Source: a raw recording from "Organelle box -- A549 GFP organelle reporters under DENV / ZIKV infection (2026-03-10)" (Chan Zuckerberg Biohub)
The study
Live A549 human lung adenocarcinoma cells, each well carrying one GFP-tagged organelle marker (NPM1, H2BC21, ACTB, SLC3A2 or G3BP1), were imaged in 3D every 6 h on a spinning-disk confocal in two uninfected wells, a dengue-infected well and a Zika-infected well.

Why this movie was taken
It is one of 16 fields from Zika well D4 with this marker, in a collection that allows organelles to be compared across conditions; it was not chosen for what it shows. Left panel: GFP-SLC3A2, marking plasma membrane, as a maximum projection that may not span the full cell depth (gamma 0.7; brightest parts can saturate). Right panel: label-free phase of the same field, one plane. 0.353 µm per pixel. Four frames, at 0, 6, 12 and 18 h after the first; filming began a few hours after virus was added, dose not given. No channel reports which cells are infected. Cells can move, divide or detach unseen between frames. Bleaching, drift and focus are uncorrected. Fields of one well may overlap and are not independent replicates.

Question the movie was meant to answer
Do the membrane marker, cell shape, cell number or phase appearance change over 18 h in a Zika-exposed well, and does any change differ from that in uninfected or dengue wells?

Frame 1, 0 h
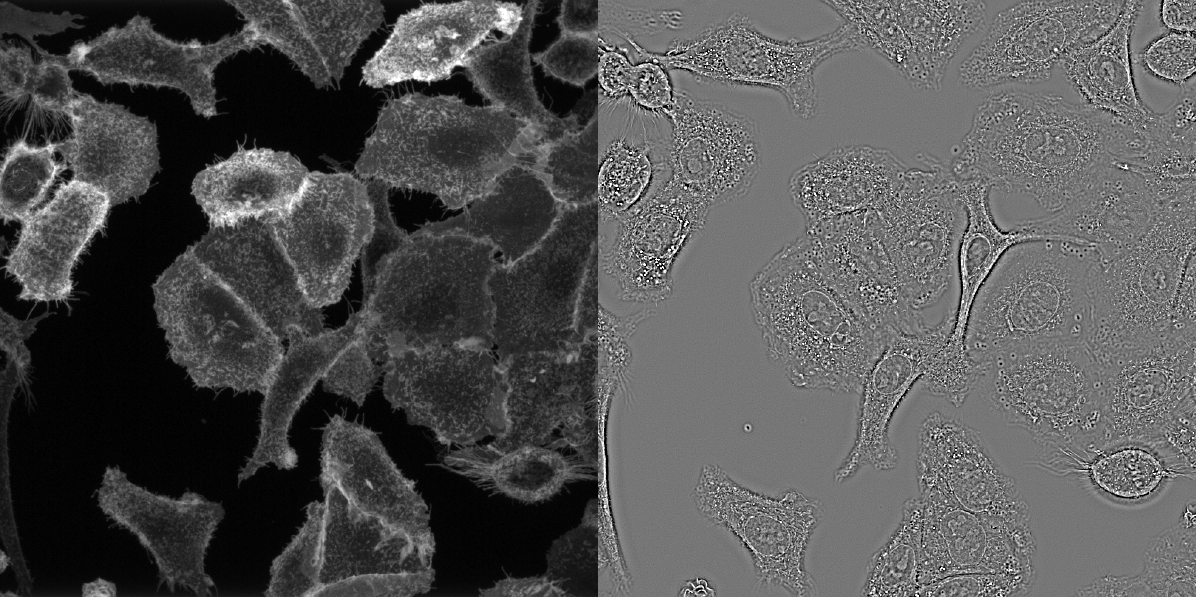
These A549 lung epithelial cells carry GFP on SLC3A2 (CD98 heavy chain), a glycoprotein that, from other work, brings amino-acid transporters such as LAT1 to the plasma membrane and supports integrin signalling. The marker therefore outlines the surface through which the cells feed, adhere and touch neighbours. Zika virus is known to enter by endocytosis and replicate on remodelled ER, so surface changes would probably be indirect, through altered trafficking, adhesion or cell death. The series asks whether any appear over 18 h.

At this first time point most cells are well spread, in cohesive islands with open substrate over roughly a third of the field. SLC3A2 covers their surfaces in short, worm-like structures, probably microvilli and small folds, and fine protrusions fringe free edges. Contacts are brighter, as expected where two membranes meet or stand upright. Cells differ severalfold in signal even within an island, probably from unequal expression plus differences in height and folding. Phase shows mostly smooth, oval nuclei with nucleoli and granular cytoplasm, without obvious widespread vacuolation.

The population is already cycling. At the upper left two small rounded cells abut, trailing a fan of retraction fibres, the arrangement expected of a cell finishing division; another rounded cell sits in the far-left island. A compact cell near the lower right edge is also held by radiating fibres, suggesting mitotic rounding, detachment or incomplete respreading. Nothing here distinguishes infected from uninfected cells; this is an early post-exposure reference, not a pre-infection baseline.

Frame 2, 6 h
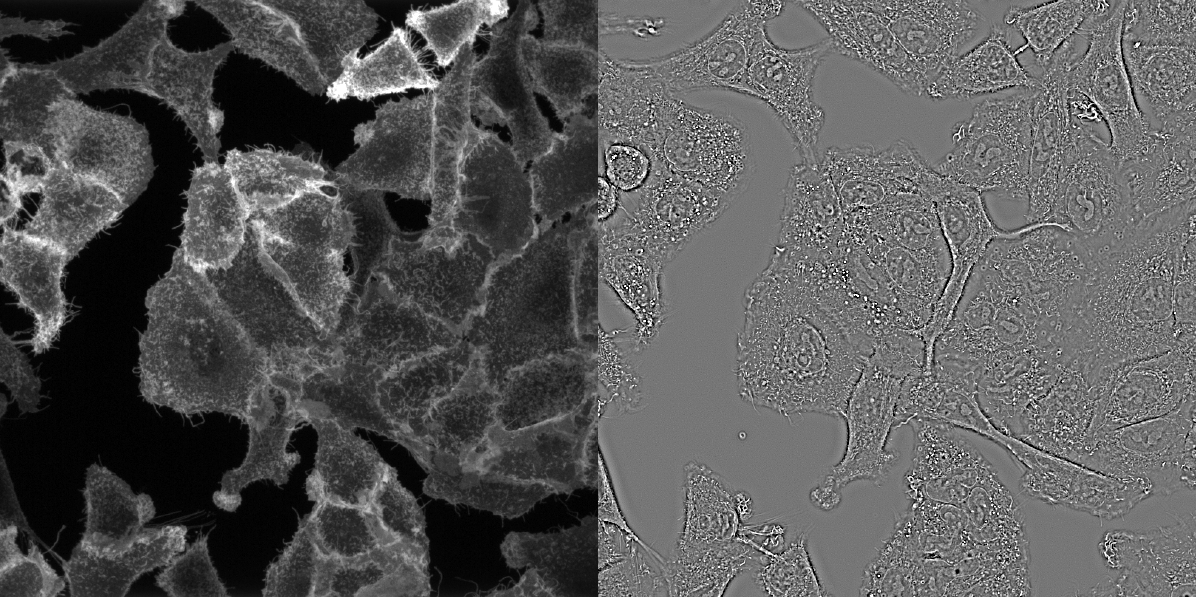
The population is still growing and rearranging, with probable divisions outweighing any visible loss. The strongly labelled cell at the upper right has been replaced by two similarly bright neighbours, still joined in phase by a thin straight bridge with a central thickening, which is probably the intercellular bridge and midbody left by cytokinesis. The bright oval cell capping the central island has given way to a side-by-side pair. SLC3A2-GFP level varies so much between cells that matched brightness supports sisters sharing inherited membrane and marker. Mitosis itself fell between frames. The elongated upper-left cell likewise now appears as two nucleated cells.

In the far-left island, the rounded pair with retraction fibres has respread, while the single rounded cell has given way to two rounded cells side by side, probably a newer division.

Islands have also closed on one another: cell cover rises from about 67 to 77% of the field, the right-hand sheet is more continuous, and an upper-left cell reaches the central island, probably through lamellipodial spreading and adhesion remodelling. The compact lower-right cell with radiating fibres is no longer recognisable; spread cells lie nearby, so respreading is plausible, but detachment is not excluded. SLC3A2 remains on microvilli-like structures and contacts, and phase shows no widespread vacuolation or rounding. Any Zika effect is therefore not evident here, although infected cells cannot be identified.

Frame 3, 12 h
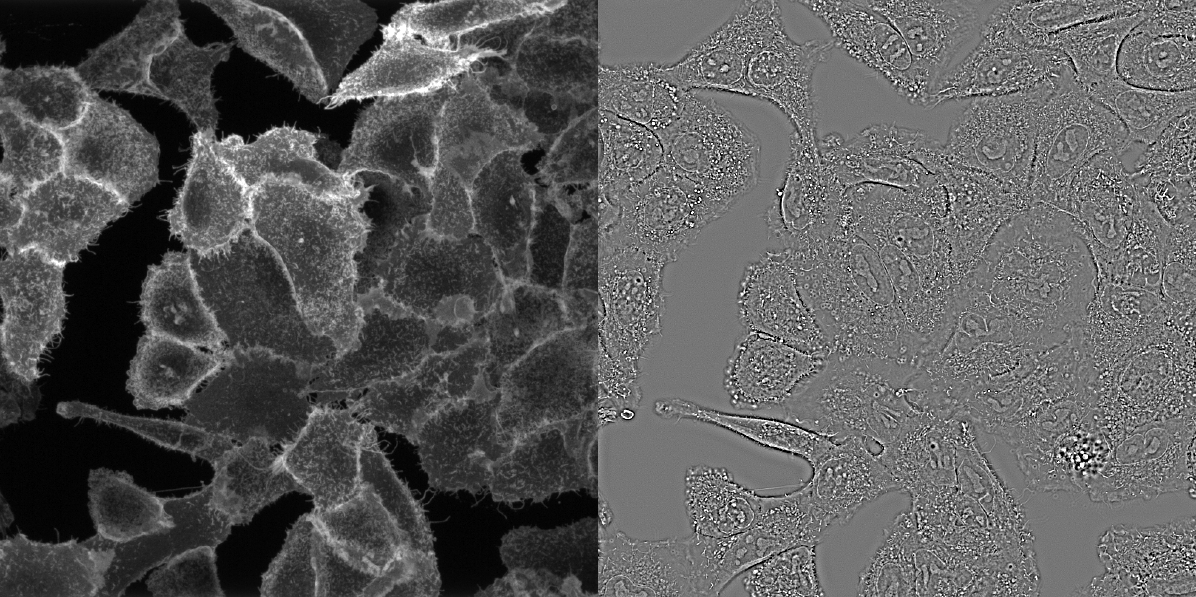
The epithelium is still dividing and respreading 12 h into filming, with cells now over about 82% of the field and no population-wide sign of virus damage. The large cell on the left flank of the central island has given way to two compact neighbours of similar size and SLC3A2 brightness, probably daughters, although mitosis fell between frames. Each has a small bright cluster over its centre, which could be marker in Golgi or recycling endosomes, or folds on the upper surface; the projection cannot separate these. The large cell before them carried similar patches over its centre at 0 h and fainter ones at 6 h, so they are not specific to division. A dim, flat cell now fills the space beside them.

In the far-left island, the rounded cells seen in phase at 6 h are replaced by spread cells with continuous contacts, consistent with respreading after division. The bright upper-right pair has lengthened, and a spindle-shaped cell now reaches onto open substrate, so motility persists.

Phase also shows one cluster of coarse, high-contrast beads, nearly 20 µm across, in the lower-right sheet. SLC3A2 over it shows only a short bright streak in otherwise ordinary microvilli-like texture, so dead-cell remnants lying on the sheet are more likely than a change in the cell beneath; local vacuolation remains possible. A few cells in the right-hand sheet hold coarse curved structures beside the nucleus, of unknown nature. None of this can be assigned to Zika.

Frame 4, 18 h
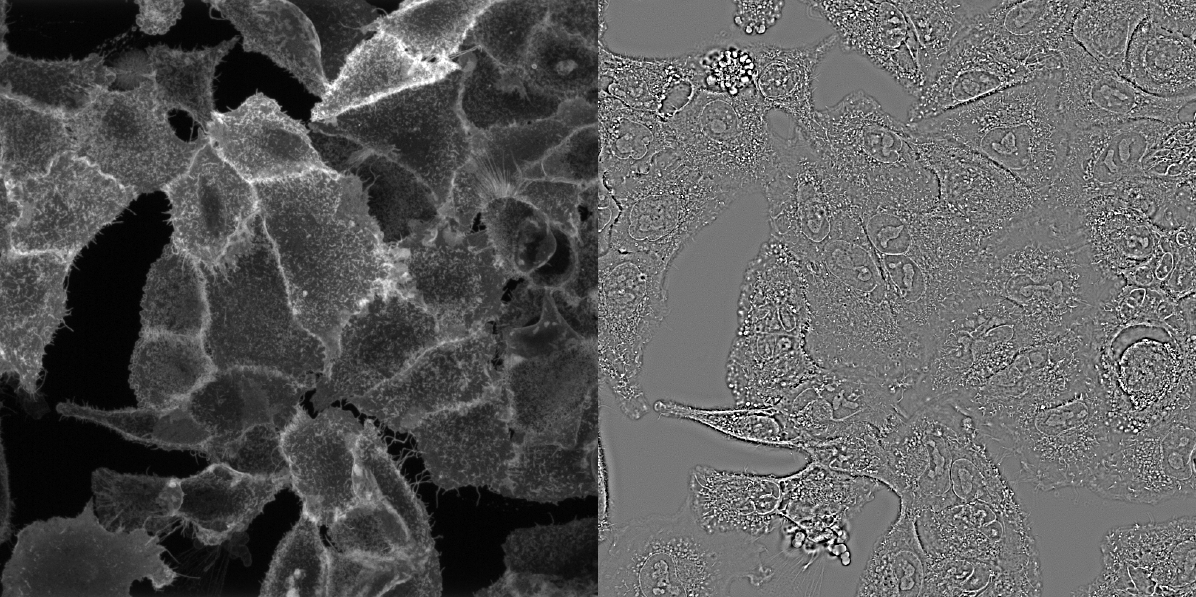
Many cells now have misshapen nuclei, the most widespread phase change so far. About a third of the clearly visible nuclei (15 of 42 counted by eye) are deeply indented, kidney-shaped or lobed, against none of 19 at 0 h. In the clearest, beside the left-flank pair, a rounded granular body presses into the nucleus. In other work Zika gathers ER into a compartment beside the nucleus and bends it into a bean shape, in most infected astrocytoma cells by 24 h (PMC8699624); in A549 cells its replication vesicles also cluster on one side of the nucleus (PMC13288479). That is a plausible cause here, but nothing reports virus, and crowding or division errors can also deform nuclei.

Probable death has increased. Blebbed bodies lie on the upper-left cells, beside the lower-left group where thin fibres trail onto the substrate, and at the upper edge, where one rich in SLC3A2 has shed a trail of membrane beads. In the right-hand sheet one granular body about 20 µm wide lies under a clear crescent with no bright SLC3A2 rim, perhaps a vacuole or engulfed cell. A neighbouring cell with radiating fibres may be dividing or detaching. The earlier lower-right bead cluster has gone.

Spreading continues: the far-left and upper-left cells now meet the central island around a small hole. The left-flank pair share a straighter contact, have dimmed and have lost their central SLC3A2 clusters. SLC3A2 still marks microvilli-like structures and contacts in most cells.

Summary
A549 cells form an adhesive, motile epithelium. SLC3A2, which partners amino-acid transporters and supports integrin signalling in other work, marks the surface they feed and adhere through. At 0 h, spread cells formed islands separated by open substrate, with marker on probable microvilli, fringing protrusions and bright contacts, and an abutting rounded pair suggested late division. By 6 h, single cells had been replaced by pairs of matched brightness, one pair still joined by a probable midbody bridge, and the right-hand sheet had become more continuous. At 12 h, two compact cells replaced the large cell on the central island's left flank, rounded far-left cells had given way to spread ones, and a coarse bead cluster, probably dead-cell remnants, lay on the lower-right sheet. By 18 h, the left and central islands had joined, about a third of scorable nuclei were deeply indented or lobed, and several blebbed bodies suggested more cell death. Growth and contact formation therefore continued alongside nuclear deformation and local death. Mitoses and deaths themselves fell between frames.

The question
The movie answers the question partly. SLC3A2 stays on surface structures and contacts, and its typical level over cells changes little (median up about 10% over 18 h, a rough figure from a projection), with no population-wide loss or internalisation. Cell cover rises from about 67 to 84% of the field. It also rises in three uninfected fields (33-43 to 56-69%), one dengue field (60 to 81%) and another Zika field (61 to 82%), so Zika exposure did not visibly stop spreading; cell number was not counted. Blebbed bodies occur in an uninfected field too, so the deaths alone are not evidence of infection. The phase change that may differ is nuclear shape. At 18 h, by eye, deeply indented or lobed nuclei were 15 of 42 here, 3 of 22 in the other Zika field, 7 of 28 in the dengue field and 2 of 62 across three uninfected fields; at 0 h here, 0 of 19. This suggests a change with flavivirus exposure, but not one specific to Zika. The uninfected fields are sparser, so crowding may contribute, only one well per virus was seen, and infected cells are unidentified. The difference is therefore suggested, not established.

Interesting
1. Neighbouring cells differ strongly in SLC3A2-GFP, and the bright upper-right cell (0 h) is followed by a bright pair through 18 h, joined at 6 h by a probable midbody bridge. Marker level may be inherited over at least one division. Confidence is fairly high for this pair. Frequent imaging with a nuclear marker and per-cell intensity could test it.

2. At 18 h many nuclei are bean-shaped or lobed, in the clearest case around a rounded granular body. Zika's ER-derived compartment beside the nucleus does this in other work (PMC8699624), and its replication vesicles cluster beside the nucleus in A549 cells (PMC13288479). Confidence is high that nuclei change shape, low to moderate on cause. An ER marker with double-stranded RNA or viral antigen staining, in density-matched wells, would test it.

3. At 18 h, the right-hand sheet contains a granular body under a clear crescent, without a bright SLC3A2 rim, and separately a cell crossed by curved SLC3A2-positive membrane. These could be engulfed cells, large vacuoles or overlapping cells. Confidence is low. Full-depth stacks, an acidic-compartment dye, a death reporter and Zika antigen staining would distinguish them and test any link to infection.

